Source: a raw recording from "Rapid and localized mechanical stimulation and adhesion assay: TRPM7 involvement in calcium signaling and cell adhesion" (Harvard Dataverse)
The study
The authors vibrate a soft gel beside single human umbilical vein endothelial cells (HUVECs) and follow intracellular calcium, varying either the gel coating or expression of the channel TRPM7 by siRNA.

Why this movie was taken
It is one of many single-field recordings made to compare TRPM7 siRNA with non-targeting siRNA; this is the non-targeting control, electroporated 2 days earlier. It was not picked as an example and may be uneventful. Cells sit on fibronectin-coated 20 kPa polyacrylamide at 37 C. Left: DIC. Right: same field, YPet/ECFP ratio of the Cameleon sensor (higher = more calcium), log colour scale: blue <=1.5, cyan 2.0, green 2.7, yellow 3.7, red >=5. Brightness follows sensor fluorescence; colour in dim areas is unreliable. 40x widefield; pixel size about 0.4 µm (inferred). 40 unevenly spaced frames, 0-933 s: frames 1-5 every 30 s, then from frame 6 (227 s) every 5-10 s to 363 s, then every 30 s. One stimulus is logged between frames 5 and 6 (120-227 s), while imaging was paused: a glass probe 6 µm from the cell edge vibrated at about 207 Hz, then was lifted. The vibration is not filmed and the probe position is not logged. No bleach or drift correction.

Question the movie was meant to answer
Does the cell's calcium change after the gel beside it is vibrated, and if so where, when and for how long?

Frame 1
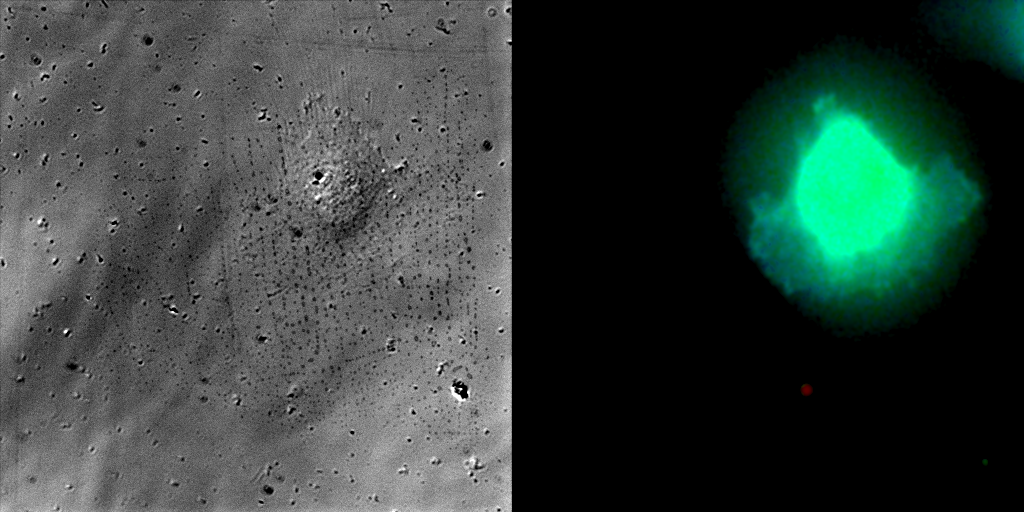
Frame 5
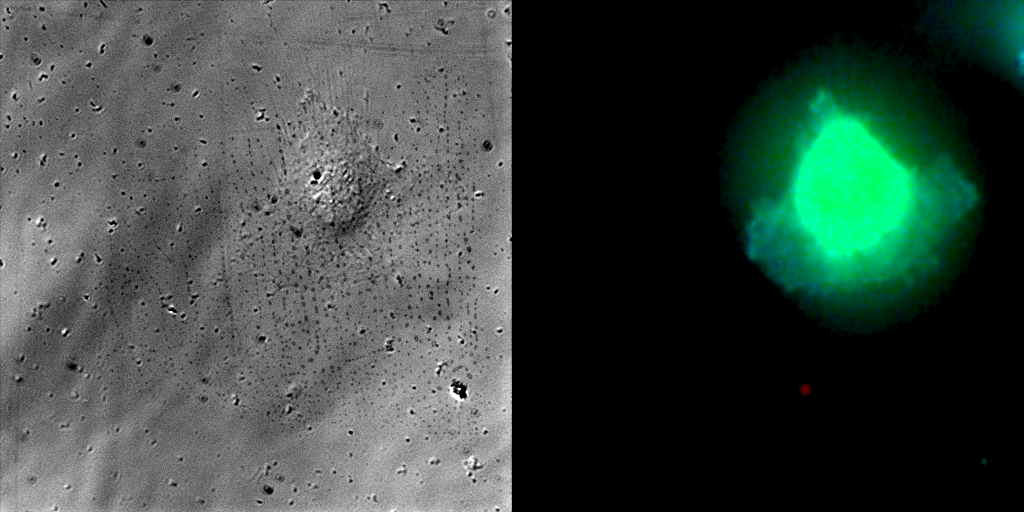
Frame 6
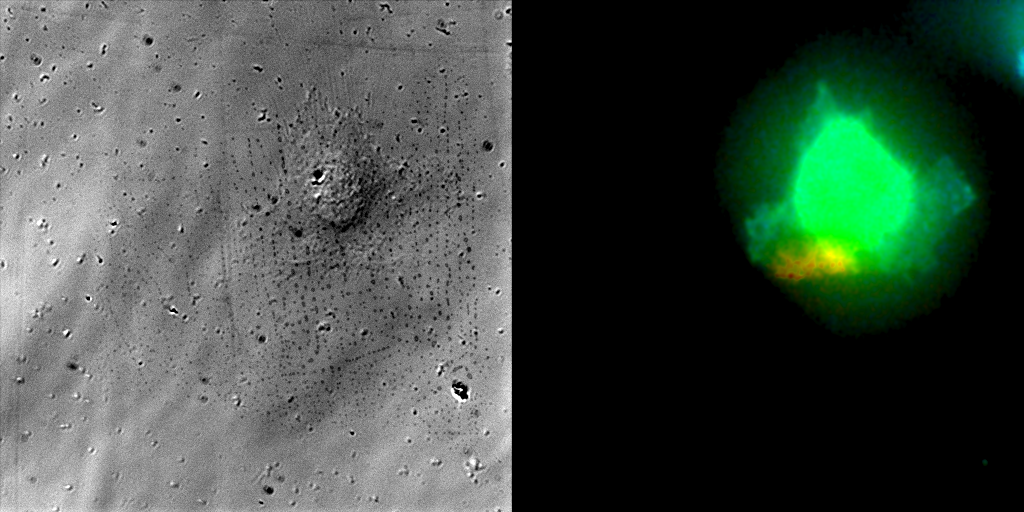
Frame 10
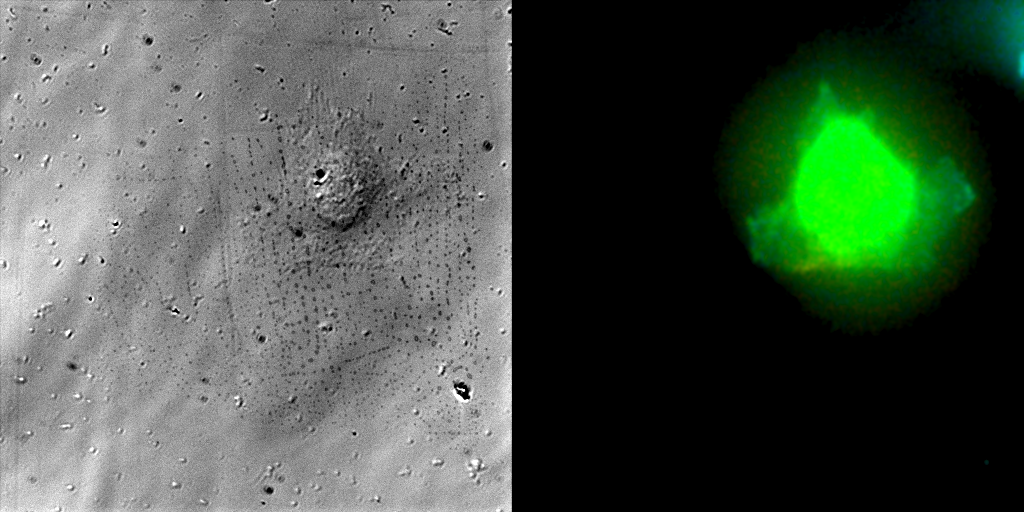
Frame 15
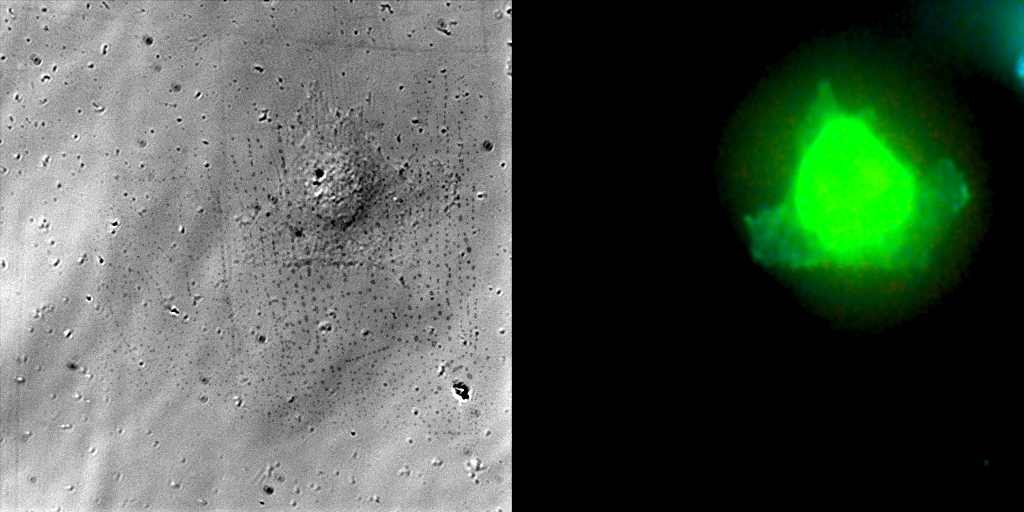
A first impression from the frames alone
Local lamellar calcium elevation still growing when filming resumes, then a graded sweep that loads the whole body. Seen: a patch confined to one lower lamella reads about 3.6-4 in the first frame after vibration, enlarges into frame 7, then shrinks to a marginal strip while the body rises from its near side to its far side. By the earlier measurements the half-rise crosses about 30 µm in about 10 s. Known: this is slow for a regenerative endothelial wave and within reach of buffered diffusion. Inference: a long-lived local entry site (held-open channels or a small membrane wound) fed the body, but the far end gaining as much as the middle hints at added store release. Growth after the probe was lifted implies that entry or release outlasts the force.

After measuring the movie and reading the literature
Calcium enters one edge, then fills the cell
In one blood-vessel cell, shaking the gel beside it was followed by high calcium at one edge that had pulled back, and over about 30 seconds the rise reached the far side, at a pace that diffusion slowed by binding could give, alone or with some release from internal stores.

What could not be tested comes first: no dye, store or external-calcium manipulation and no sham movie exist here, so the route of entry and the share of store release are inferred, from one cell and one stimulus.

A HUVEC on a soft gel was stimulated by vibrating the gel beside it while filming was paused. When filming resumed, calcium was high in one part of the lower lamella and little changed elsewhere. Five seconds later the patch was larger (443 to 738 µm2), then it faded by about 263 s while the body rose from near side to far side, in every direction measured. Half-rise crossed about 32 µm in 9 s. The observation is confirmed, with one qualification: the patch widened but its peak fell (4.26 to 4.08), so growth does not show that entry outlasted the force.

The edge had changed as well. Between frames 5 and 6 it withdrew about 3-6 µm where it could be tracked, became straight, and crept in afterwards. Smoothing, compression and motion between exposures act over a few pixels and cannot give a one-signed patch and a 50-µm sweep.

How did the body fill? Diffusion driven by the measured near-side trace, with a closed far end and no release, fits along four axes with D of 22-27 µm2/s, better than a constant-speed front. So the far end gaining as much as the middle does not imply store release, as the reader suggested. But the test does not exclude it. In two dimensions the source-free model needs 40-55 µm2/s, and in both geometries a uniform source supplying up to about a third of the gain fits slightly better. The body also stayed raised beyond 423 s, which needs continuing entry, release or weak removal.

The pattern is uncommon in what I opened. Of eight stimuli in five other movies, two gave a clearly one-sided new patch, one of these a later far rise; three gave nothing. The only other fast-growing patch had the probe still in view. Pure diffusion fits the two cells with patches poorly, so no general rule follows.

The source paper reports a rise near the probe that weakens with distance. The laboratory's 2011 paper describes local and global responses that need external calcium and, for most global ones, stores; this cell is global by its rule. It is a well-timed case of a known response. What is left as new is the timing in one cell, the edge retraction, and a caution about reading far-end gain as release.

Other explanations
1. Local entry followed by IP3/ER release as the main filler, the sister paper's model for 'global' responses. By its rule (far rise at least half of near) this cell is global: near third 2.29 to 2.93, far third 2.32 to 2.76 at its highest. For: thapsigargin and U73122 made most responses local; small fit gain with a source. Against: no steep regenerative front, no far-end overshoot, adequate source-free fit. About 30%.
2. Entry route, wound or channels (a separate question, untested). Wound, about 30%: abrupt edge retraction, highest ratio at the withdrawn margin, long plateau; against, no clear loss of sensor glow (side halos rose; the bottom halo fell as the margin withdrew). Stretch-gated channels, about 60%: gadolinium effect in the sister paper.
3. Entry outlasting the force, the reader's inference. Patch growth is also given by outward spread of calcium already inside, since the peak did not rise. Cannot tell, about 40%; the exact time of vibration is not logged.
4. Exposure motion, focus, compression or display artefact: about 3%, for the reasons under the observation.

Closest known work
PMC3203865 (opened in passages) is nearest: same laboratory, HUVECs, gel vibration, sensor. Same: one-sided start and whole-cell rise, entry and store dependence, 80% global and 20% local. Differs: lateral vibration at about 140 Hz; responses sorted by near and far rise; no diffusion fit in the passages read. Left as new: only the 5-s timing in one cell, the model test of whether far-end gain implies release, and the accompanying edge retraction.
PMC4422584 (opened in passages): source paper; local rise near the probe, maxima only.
PMC7895973 (opened in passages): laser-wounded MCF7 cells, fitted D = 27 µm2/s, signal peak at 5-7 s. Same: local calcium spreading by diffusion. Differs: known wound, other cell type; my D (22-55 by model) only overlaps it.
PMC8429465 (not opened, abstract): TRPM7 calcium entry at membrane microdomains by FRET; no gel vibration in the abstract.

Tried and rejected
Far-end gain as proof of release: a closed-end diffusion model gives it without release. A close match of D to the published 27 µm2/s: dropped, since the two-dimensional model moves it to 40-55. Straight against square-root progress of half-rise times: residuals 0.76 and 1.1 µm, the straight line slightly better, not separable at 5-s sampling. Calcium budget: the body's lower-bound gain after 232 s exceeds or falls short of the lamella's loss depending on the assumed sensor curve. Gel displacement maps: mostly rigid drift with failed matches; no traction claim. Halo as a leakage measure: confounded by a step in brightness between frames 5 and 6 and by the withdrawn margin.

